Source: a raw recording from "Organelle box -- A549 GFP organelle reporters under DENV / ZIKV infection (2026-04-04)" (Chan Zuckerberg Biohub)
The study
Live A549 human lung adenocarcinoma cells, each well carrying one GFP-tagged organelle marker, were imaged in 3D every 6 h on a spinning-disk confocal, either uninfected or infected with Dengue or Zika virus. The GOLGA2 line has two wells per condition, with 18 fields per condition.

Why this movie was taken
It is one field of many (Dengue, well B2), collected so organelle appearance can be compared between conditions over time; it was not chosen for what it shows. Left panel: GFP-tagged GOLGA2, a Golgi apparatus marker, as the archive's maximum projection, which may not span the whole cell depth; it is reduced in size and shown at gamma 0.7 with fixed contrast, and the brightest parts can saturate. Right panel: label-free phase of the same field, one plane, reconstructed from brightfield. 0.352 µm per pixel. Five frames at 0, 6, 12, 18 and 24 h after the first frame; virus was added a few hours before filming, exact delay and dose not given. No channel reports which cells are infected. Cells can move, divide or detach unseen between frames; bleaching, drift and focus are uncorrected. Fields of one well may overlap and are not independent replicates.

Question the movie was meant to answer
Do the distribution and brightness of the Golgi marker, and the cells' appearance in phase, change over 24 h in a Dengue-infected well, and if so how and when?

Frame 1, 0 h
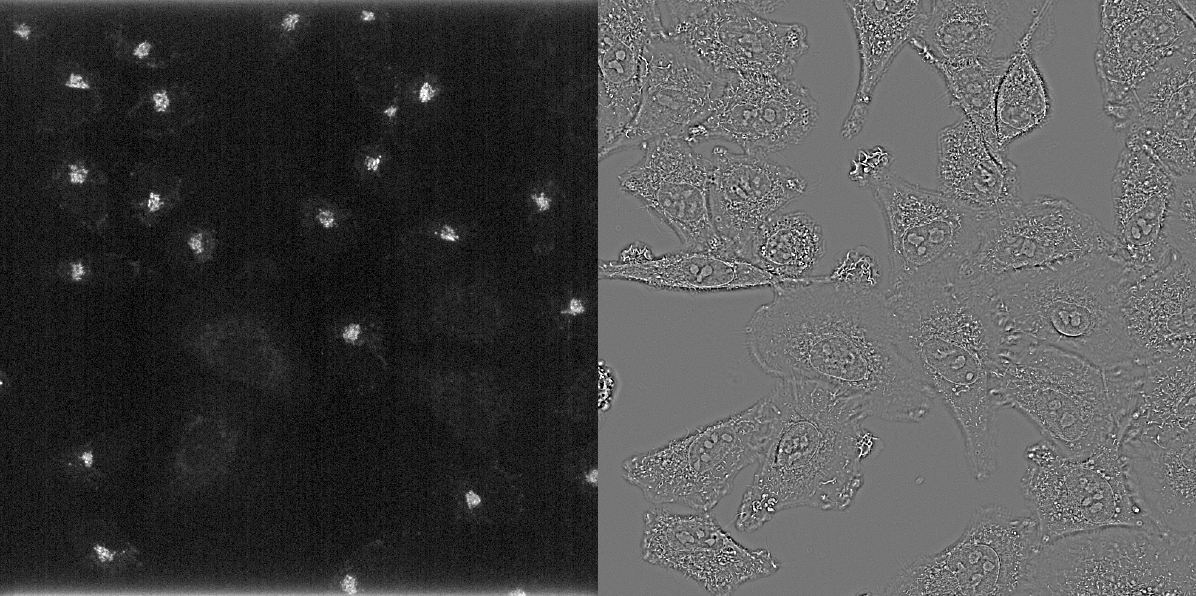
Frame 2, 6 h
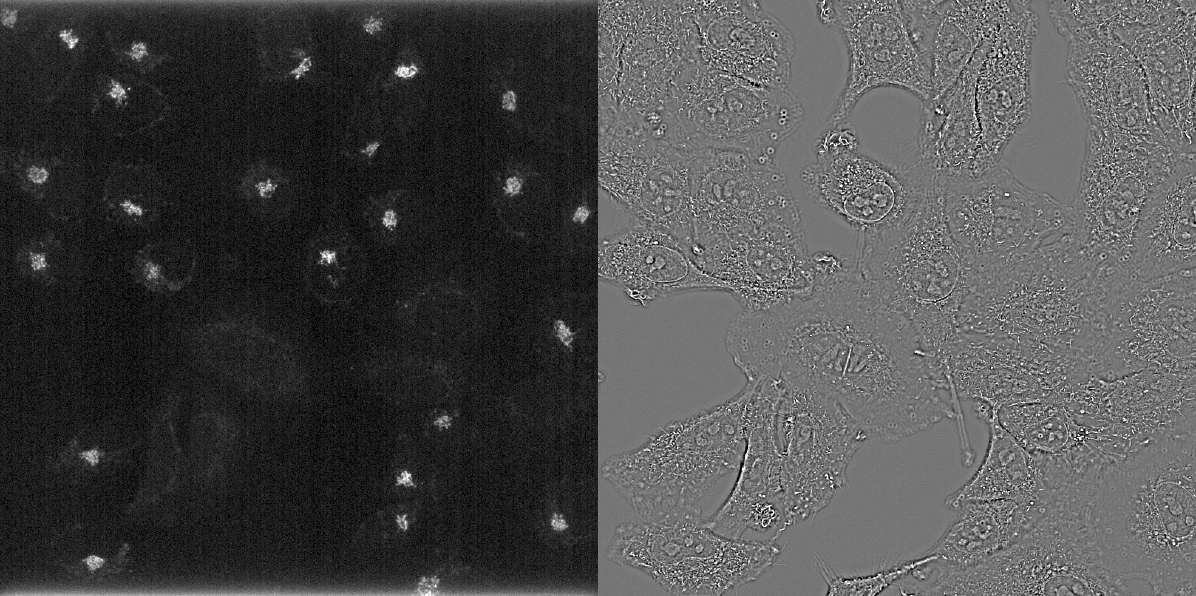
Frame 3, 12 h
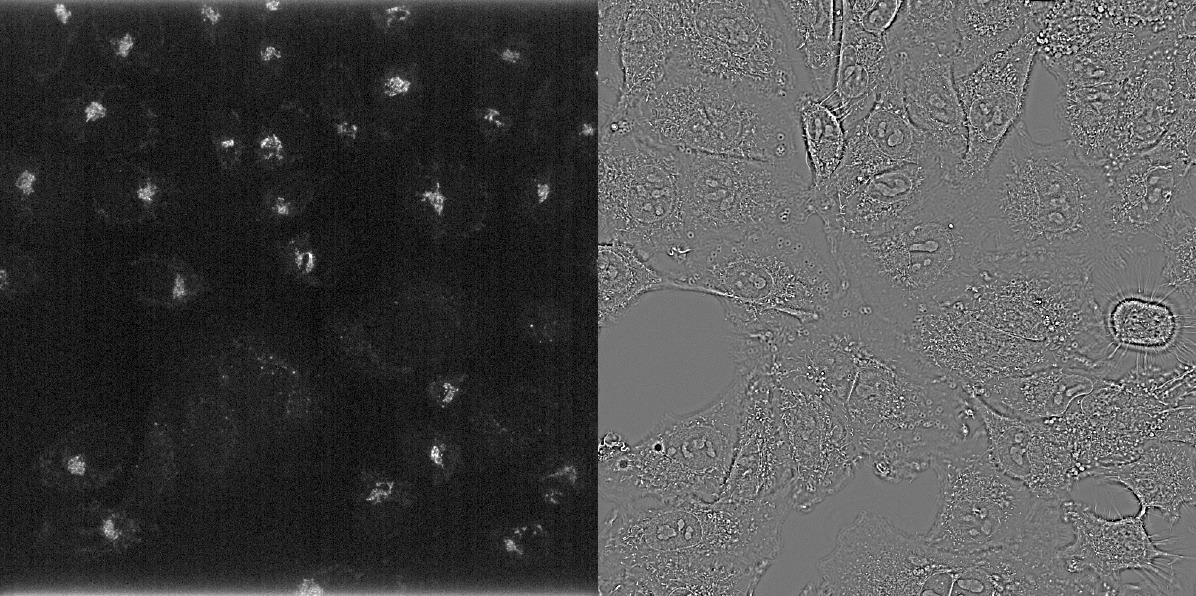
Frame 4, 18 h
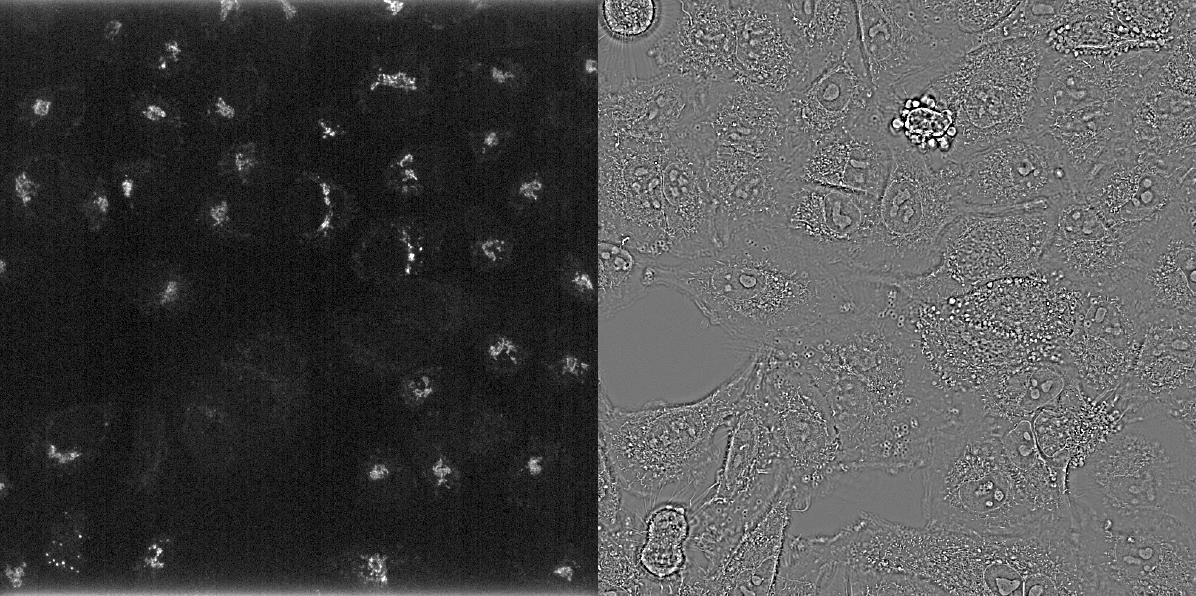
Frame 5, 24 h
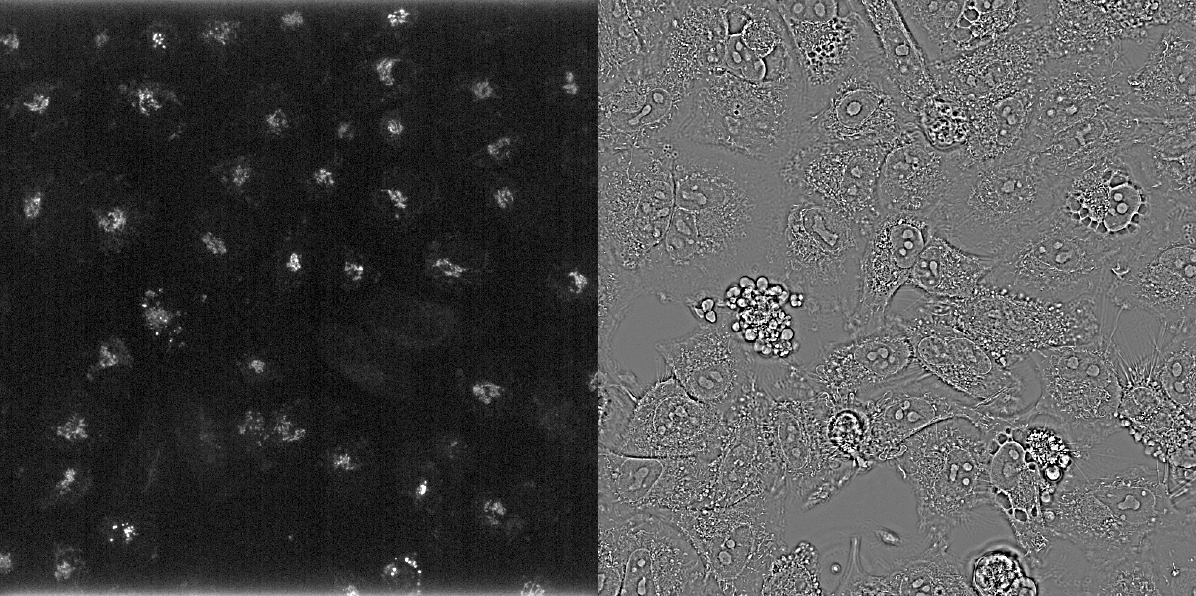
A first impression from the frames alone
Large clear vacuoles appear within one 6 h interval, and Golgi state does not follow vacuole load. Seen: several cells carry clear vacuoles several micrometres wide at 24 h, absent at 18 h. GOLGA2 at their positions ranges from a small bright compact cluster (upper left, lower right) to ragged or loose (upper right, top). Notes: vacuoles recur in two other Dengue fields and not in three uninfected ones. Established: Zika can drive ER-derived vacuolation (PMC9555206). Inference: vacuolation may be a late, fast program (paraptosis-like ER swelling, or endosome swelling) separate from ribbon loosening, because one can occur without the other in the same cell.

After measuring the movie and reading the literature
Late vacuoles in Dengue wells, Golgi not following
Between 18 and 24 hours of filming, roughly one in eleven cells in three Dengue fields fills with large clear vacuoles packed around the nucleus, and in the ten that could be measured the Golgi was no more scattered than in neighbouring cells.

Limits first. No channel shows infection, vacuole identity or death, so cause and mechanism are untested. Scoring all 18 fields per condition and faster filming could not be run.

What is seen. At 24 h the main Dengue field holds spread cells with large clear vacuoles, dark with bright rims, typically 2-4 µm and up to about 10 µm by eye; at 18 h it has none. Many ring the nucleus and granular zone. They differ from the bright blebs of dying cells, already present at 18 h. Nuclei are sharp at 18 h, so focus is an unlikely cause, although phase is a single plane.

Does it repeat? In all three Dengue fields, from two wells: 12-13 vacuolated cells per 137 Golgi objects at 24 h, 0 per 125 at 18 h. Two uninfected fields have 0 per 92. The one Zika field has no ring or foam cells but one or two ambiguous ones, so no Dengue specificity is claimed. Counts are by eye, unblinded, and fields of a well may overlap.

Does the Golgi follow? In ten measurable cells spread is 2.11 µm, against 2.46 in 113 other Dengue objects (p=0.26; within-field permutation p=0.28). Vacuole load does not predict spread (rho -0.15, p=0.68, n=10). The measure does detect the looser Golgi of other Dengue cells relative to uninfected (1.99 µm). GOLGA2 avoids vacuoles in 10 of 10 cells.

Results against a clean story. Five of ten vacuolated cells are looser than the uninfected 75th percentile and four of ten are in two or three fragments, so the Golgi is not uniformly compact. Peak brightness is higher in 8 of 10 (permutation p=0.015, uncorrected), hinting at some relation. Two automatic detectors failed. Maximum projection flattens the Golgi and could hide a link; it cannot create the vacuoles, which are in phase.

What it means. The best reading is a late vacuolating effect in a minority of cells. The nearest opened paper shows vacuolated Dengue-infected glioma cells with enlarged ER by electron microscopy (PMC10476378); Zika vacuoles of ER origin are known, and macropinosome swelling looks similar. The key Zika paper could not be opened. What remains new is small: live onset within one 6 h gap in Dengue A549 cells, and a Golgi state that does not track vacuole load in ten cells. The archive's ER and LAMP1 wells at 18-24 h would identify the compartment.

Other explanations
1. Overgrowth, medium exhaustion or well position. Against: 0 per 92 in two uninfected fields, one with more Golgi objects than the main field (54 vs 38). For: few control fields. About 8%.

2. Focus or single-plane phase. Vacuoles could be out of plane at 18 h. Against: nuclei, nucleoli and granules are sharp at 18 h. About 2%.

3. Apoptosis or engulfed debris. Blebs are bright, on rounded bodies, and present at 18 h. Two vacuolated cells lie beside dying bodies (main lower right, other3 upper right), so uptake of material is not excluded; vacuoles look clear. About 5%.

4. Macropinosome or late endosome swelling instead of ER. A549 is KRAS-mutant (established knowledge); look-alike vacuoles are described (PMC4329815). About 35%, untested.

5. Clear lakes (main upper left, Zika 18 h) may be gaps or retraction; affects 1-2 cells.

6. Stage difference: vacuolated cells may be earlier or later in infection, with Golgi change following later. Not testable without an infection marker.

7. Maximum projection flattens the Golgi, so true 3D spread could differ, and could hide a relation.

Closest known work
Nearest opened: PMC10476378, Dengue 3 in U251 glioma cells, several vacuolated cells and enlarged ER by electron microscopy, read by the authors as apoptosis-compatible. Same: Dengue and vacuoles. Differs: fixed glioma cells, no live onset, no per-cell Golgi comparison in the passages read.

PMC6971992 (opened): review of ER-derived vacuoles and paraptosis-like death in Zika-infected cells, citing Monel 2017.
PMC5470047 (Monel 2017): could not be opened; whether it tested Dengue is unchecked.
PMC9555206 (opened): Zika vacuoles in neural progenitors.
PMC7508361 (opened): Zika vacuolation in myoblasts at 48 h.
PMC8121593 (opened): Dengue and vacuolated monocytes at 24 h, linked to TNF-alpha.
PMC4329815 (opened): methuosis review, macropinosome vacuoles.

Left as new: only live onset within 6 h in Dengue A549 cells, with Golgi not tracking vacuole load in 10 cells.

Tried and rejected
Two automatic vacuole detectors rose at 24 h but also fired on edges and dying cells, including in controls, and the second missed or misfiled foam cells: not used, counts are by eye.

Golgi 'spared' or 'in one piece' rejected: 4 of 10 have 2-3 fragments and 5 of 10 are looser than the uninfected 75th percentile.

Dengue-over-Zika specificity rejected: one Zika field, p=0.47, ambiguous cells.

The first reader's 'ragged' upper-right Golgi has Rg below the field's middle (32nd percentile), though it is marginally above the uninfected 75th percentile (2.24 vs 2.23 µm).

Left out of Golgi statistics: a top-edge cell (edge glow), the left-edge cell of other3, and the uncertain corner cell of other2. Tracking the cells back to 18 h was not attempted; identity over 6 h is uncertain. First overlay script failed and was redone.

